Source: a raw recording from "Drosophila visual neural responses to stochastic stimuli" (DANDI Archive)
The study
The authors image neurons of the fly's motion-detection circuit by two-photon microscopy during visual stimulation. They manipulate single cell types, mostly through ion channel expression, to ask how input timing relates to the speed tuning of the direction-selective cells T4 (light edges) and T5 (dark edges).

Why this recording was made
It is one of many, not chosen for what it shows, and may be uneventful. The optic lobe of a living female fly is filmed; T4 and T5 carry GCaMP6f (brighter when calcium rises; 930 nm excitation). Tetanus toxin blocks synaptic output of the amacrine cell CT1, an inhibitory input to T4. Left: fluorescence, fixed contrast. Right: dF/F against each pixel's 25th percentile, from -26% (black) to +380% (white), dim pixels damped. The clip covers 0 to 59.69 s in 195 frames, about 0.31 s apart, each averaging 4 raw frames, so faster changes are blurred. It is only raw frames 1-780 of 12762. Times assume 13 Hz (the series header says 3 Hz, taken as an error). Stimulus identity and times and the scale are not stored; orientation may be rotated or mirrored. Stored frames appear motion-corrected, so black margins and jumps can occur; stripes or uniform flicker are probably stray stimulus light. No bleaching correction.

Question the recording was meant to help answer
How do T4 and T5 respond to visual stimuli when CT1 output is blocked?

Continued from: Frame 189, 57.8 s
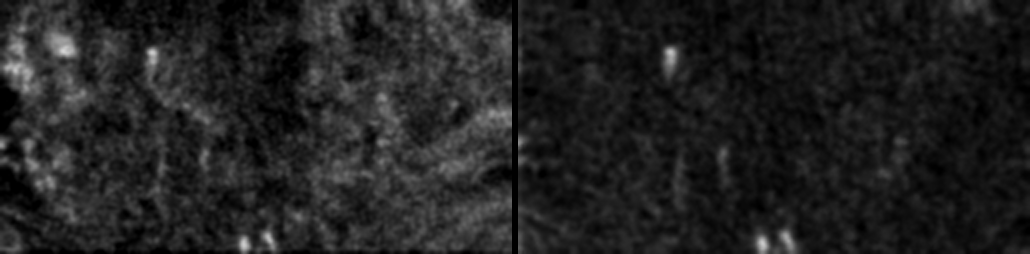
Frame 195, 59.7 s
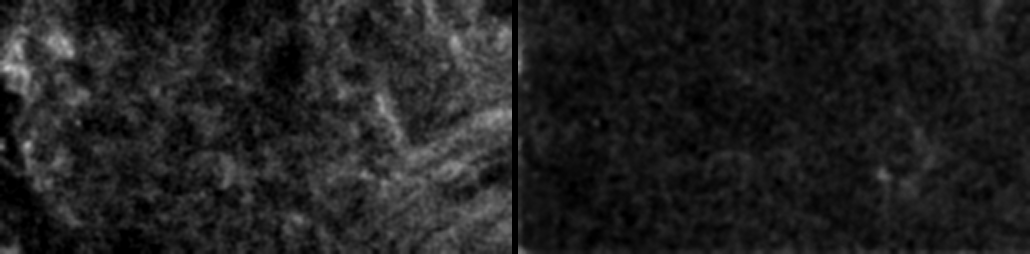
T4/T5 processes end the responses seen at 57.8 s at different times, and the clip closes close to baseline. Calcium in the mid-field knob climbs further at 58.2 s, weakens from 58.5 s and is gone by 59.1 s. The paired margin spots, which peaked about a second earlier, and the two thin neurites have largely faded by 58.5 s. This mismatch favours separate cells with differently timed input over one cell decaying as a unit, although compartments of one cell could differ. The margin spots also reached full strength before the knob at 31–33 s, so part of the order may be repeatable, but this time the knob is active for about 1.5 s rather than about four and no mesh follows. One edge cluster brightens with the knob but gains little dF/F, so a small response or a focus change could explain it.

A faint bent process near the edge clusters appears only at 59.1 s. By 59.7 s a spot and fine branches beside the bands rise weakly, perhaps beginning another response. The oblique neurite there is sharp with little dF/F, probably resting label.

Across this minute, T4/T5 activity stays local and recovers without CT1 output. Its near-silent spells, at about 2.5–5, 27.5–29.5 and 51.5–53 s, come roughly 24 s apart, which suggests a repeating visual stimulus; changed size or tuning cannot be judged without controls and stimulus times.

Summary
T4 and T5 cells compare differently timed inputs from neighbouring points in visual space. Tetanus toxin should remove CT1's inhibitory release while sparing their other inputs. Over this minute, small groups of T4/T5 processes took turns raising calcium, usually for about a second or less. Near-silent spells came about 24 s apart (2.5–5, 27.5–29.5, 51.5–53 s), and other flies in this dataset, including a genetic control, also cycle at about 24 s. The activity is therefore probably paced by a repeating visual stimulus, though some spontaneous activity cannot be excluded.

Activity was widest at 11.7 s (about a fifth of the field), 34.8 s (about a quarter) and 44.9 s (about a sixth). One bent mid-field process responded at 10.2, 12.3 and 20.6 s; a separate site nearer the edge clusters at 23.7, 30.5 and 48.9 s. A compact knob stayed active from 30.8 to 34.8 s. One arbor near the bands then reached the display limit at 34.8 s, resolved into swellings by 35.4 s, and had nearly recovered by 36.0 s. A beaded edge strand followed at 36.3–36.6 s, a strong mid-field group at 48.9 s and a hooked neurite at 56.0 s. At 57.2–58.5 s the knob, margin spots and a thin neurite of 31–34 s responded together again.

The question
This movie answers only partly. With CT1 output blocked, T4/T5 processes can still produce strong local calcium responses (34.8, 36.6, 48.9 s), recruit groups of neighbours (11.7, 44.9 s), recover (28.9, 36.0, 45.8 s) and respond again at the same sites. Strong activity never filled the field or stayed on, although a steady rise would be hidden in each pixel's 25th-percentile baseline, and weak diffuse brightening may include stray stimulus light. One genetic-control fly (Mi1 driver, no manipulation) also shows brief local responses, strongest near 11, 36 and 59 s, with recovery between them. Locality and recovery are thus not peculiar to CT1 loss.

The clip cannot show whether CT1 loss changes response size, direction selectivity or speed tuning. That needs stimulus times and directions, matched controls, more flies and confirmation that the toxin works. T4 and T5 share one label, so their responses cannot be separated here. This matters because CT1 is the only inhibitory columnar input to T5, while T4 also receives inhibition from Mi4 and C3 [PMC6338461].

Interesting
1. The same set of processes responded twice. The knob, paired margin spots and a thin neurite were active at 31–34 s and again at 57–58 s; the brighter margin spot had also fired at 7.7 s. I am confident the sites are the same. Shared receptive-field position or tuning under a repeating stimulus is the likeliest cause, but the intervals varied (about 23–27 s) and the second response was shorter. Stimulus records would tell.

2. Response duration varied: the knob lasted about four seconds the first time and about 1.5 s the second, while many neighbours faded within one. Continued drive is likelier than slow indicator decay, because the same knob recovered faster later, but overlapping neurites could contribute. Sparse labelling, faster imaging and brief local flashes would separate these explanations.

3. One arbor filled the largest area at the display limit at 34.8–35.1 s, then fell steeply by 35.7 s. Its peak cannot be ranked against the knob or marginal neurite, which also reached that limit. It could reflect a well-matched stimulus, high GCaMP6f expression or altered inhibition. Repeated identical stimuli, with and without CT1 output, could test this.

